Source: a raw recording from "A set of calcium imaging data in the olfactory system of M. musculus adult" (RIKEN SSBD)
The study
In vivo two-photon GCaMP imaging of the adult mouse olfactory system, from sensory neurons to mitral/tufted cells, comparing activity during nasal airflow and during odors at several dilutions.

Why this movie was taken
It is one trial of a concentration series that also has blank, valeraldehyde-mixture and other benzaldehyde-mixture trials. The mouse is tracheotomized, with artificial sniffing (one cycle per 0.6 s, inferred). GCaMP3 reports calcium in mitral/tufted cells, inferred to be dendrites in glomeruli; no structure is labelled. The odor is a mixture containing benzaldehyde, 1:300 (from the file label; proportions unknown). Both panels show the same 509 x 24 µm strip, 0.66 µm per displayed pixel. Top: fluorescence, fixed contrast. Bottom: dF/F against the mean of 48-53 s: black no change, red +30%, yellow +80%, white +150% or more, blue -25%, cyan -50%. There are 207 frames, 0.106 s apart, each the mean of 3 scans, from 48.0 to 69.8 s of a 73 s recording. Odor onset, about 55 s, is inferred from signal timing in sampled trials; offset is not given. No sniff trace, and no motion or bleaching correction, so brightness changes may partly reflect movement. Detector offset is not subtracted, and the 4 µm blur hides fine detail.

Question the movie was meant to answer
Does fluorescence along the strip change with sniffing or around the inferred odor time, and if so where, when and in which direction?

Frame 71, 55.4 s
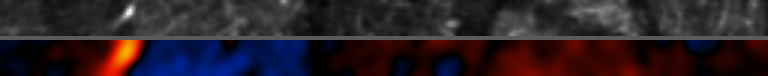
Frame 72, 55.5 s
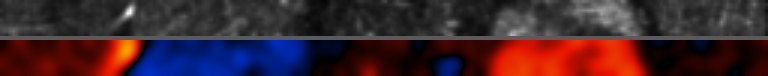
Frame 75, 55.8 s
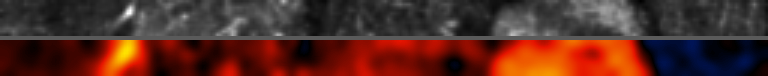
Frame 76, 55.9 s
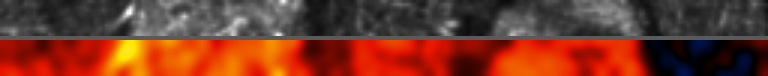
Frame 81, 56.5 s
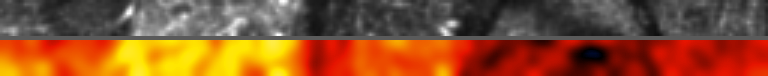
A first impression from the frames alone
One glomerulus switches from odor excitation to deep suppression within about 2 s, while its neighbours stay excited. Frames: the second tuft is among the first to respond (about +30% at 55.5 s, up to +45-50%). It then falls as the first tuft and near end build, is negative by 57.3 s, and reaches about -35% by 60.4-61.0 s. It stays there after its neighbours' excitation collapses at 61.3-61.9 s. The summary records that at 1:900 the same tuft stayed excited, so the sign may depend on concentration. Inference: lateral inhibition recruited by the later glomeruli fits the order of events, but it should fade once those glomeruli fall silent, and here the low persists for seconds. Depolarization block or adaptation of the sensory axons, receptor antagonism within the mixture, or slow presynaptic inhibition are therefore real rivals.

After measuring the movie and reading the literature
A smell excites, then silences, one bulb region
In one recording from a living mouse, a patch in the brain's smell centre was among the first to light up to a strong smell, dropped below its resting level within about two seconds while its neighbours stayed active, and was still low eight seconds after they switched off; in the one recording at a third of the strength it stayed lit, and what causes the drop is not known.

What could not be tested comes first: there is no second 1:300 trial, no imaging of sensory axons, no drug block, no single odors and no calcium-independent channel. The cause is therefore open.

What is seen is firm for this trial. The strip crosses several glomerulus-like tufts of mitral/tufted dendrites. At 1:300 the second tuft half-rises at 55.45 s, before tuft 1 (56.10 s) and the near end (56.30 s), peaks at +40%, crosses zero at 57.1 s and reaches -34% at 61.2 s, when both neighbours are still near +100%. All 28 single frames at 58-61 s and all 64 at 63-69.8 s lie below the lowest baseline frame, and 119 of 125 small blocks of the tuft darken. The sniff-locked ripple falls from 0.100 to 0.013. Drift is below 1 um, and a body at the tuft's edge keeps its brightness. Averaging, blur and colour coding did not produce it.

How general is it? A low occurs in 3 of 4 odor trials and not in the blank. The strong rise followed by a low occurs in 1 of 4. Both valeraldehyde trials show a low after little excitation. At 1:900 the tuft rises to +67%, sags to +14%, and is back at +33% after the neighbours collapse.

Two causes are about equal, 35% each. Loss of sensory drive fits the lost sniff locking and slow recovery, and tuft 1 also ends below baseline in 3 of 4 odor trials. Against it, only 1 of 3 lows follows strong excitation of that tuft, and strong excitation at 1:900 leaves none. Lateral inhibition fits the order of events, the strong activity of tuft 1 in all 3 lows, and the rebound at 1:900. Against it, release at offset appears in only 1 of 4 odor trials. I first thought a lateral model failed, but that tested one time constant only; fast plus slow inhibition reproduces the low at 1:300, though its time constants were chosen with the late data in view, and shared weights fail at 1:900. Receptor antagonism and local inhibition remain possible.

The blank is a weak control: this tuft's resting sniff ripple is small there, and another region rises slightly at odor time.

The source paper could not be read. The nearest opened paper, PMC11908152, shows output that rises then falls with concentration in nearly half of glomeruli; biphasic glutamate signals are in PMC8059884. This is a new case of a known kind. What is left is the within-trial reversal with a long low in an early responder: one trial, one tuft, one mouse.

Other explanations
C. Receptor antagonism or inverse agonism by mixture components (about 15%). For: Val 1:100 is almost purely suppressive. Against: at 1:300 excitation comes first. Test needed, single odors: not available.
D. Intraglomerular feed-forward inhibition or M/T self-inhibition (about 10%). For: concentration dependence. Against: 12 s recovery is long.
E. Motion, focus, bleaching, blood or display (about 5%). Against: checks. Axial motion cannot be fully tested.
The 1:900 rebound has two readings: release from inhibition, or residual odor at a lower, still exciting level. With no odor trace they cannot be separated.

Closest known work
All opened as passages around search words, not in full.
PMC11908152 (opened), nearest: M/T glomeruli in awake mice; nearly half show increasing-then-decreasing concentration responses, more so in sensitive glomeruli; modelled by intra- and interglomerular inhibition. Same: an early, probably sensitive glomerulus gives less output to more odor. Differs: its examples stay excited and it says the drop is not rapid adaptation; here the sign reverses within a trial. What is left: the within-trial reversal with a seconds-long low and lost sniff locking, in one trial.
PMC8059884 (opened): biphasic excited-and-suppressed glutamate signals in 3.5% of glomerulus-odor pairs; M/T calcium suppression nearly always has glutamate suppression. Biphasic responses are thus known and a presynaptic site is plausible.
PMC4585128 (opened): habituation of glomerular responses over minutes from peripheral adaptation; cites Lecoq 2009 (not opened) for fast peripheral adaptation to high concentration. Differs: reduced later responses after 30 s odor, no low reported in the passages read.
PMC12236928 (opened): M/T cells of later glomeruli suppressed by earlier ones; here the early one is silenced.
PMC4672005 (opened), PMC5890244, PMC7335155, PMC5517565, PMC13116878, PMC3610170: opened; adaptation, polarity diversity, antagonism, input-output or background only; no match in passages read.
PMC6175855: search abstract only, not opened.

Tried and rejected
Rejected: XY drift (at most 0.9 displayed px = 0.6 um here; up to 2.9 px = 1.9 um in Val 1:100); sniff averaging, 4 um blur or colour decoding as the cause (single frames and gray blocks). The movie's 3-scan mean and excerpt cannot create a low lasting over 12 s, but the excerpt ends before recovery.
Withdrawn: my first test, in which lateral inhibition with one time constant failed to predict the low, does not reject lateral inhibition, because adding a slow part fits.
Measurements against a clean reading: the blank is a weak control (tuft 2 sniff modulation 0.015 against 0.08-0.10 in odor trials), and the middle region rises up to +0.13 at odor time in the blank, so air-valve effects or residual odor are possible. Tuft 1's early dip while tuft 2 starts is in 2 of 2 Bz but 0 of 2 Val trials.
Tests that could not be run: a 1:300 repeat, terminal imaging, GABA block, single odors, calcium-independent channel. One motion script failed, rerun in a check. Ten searches used.

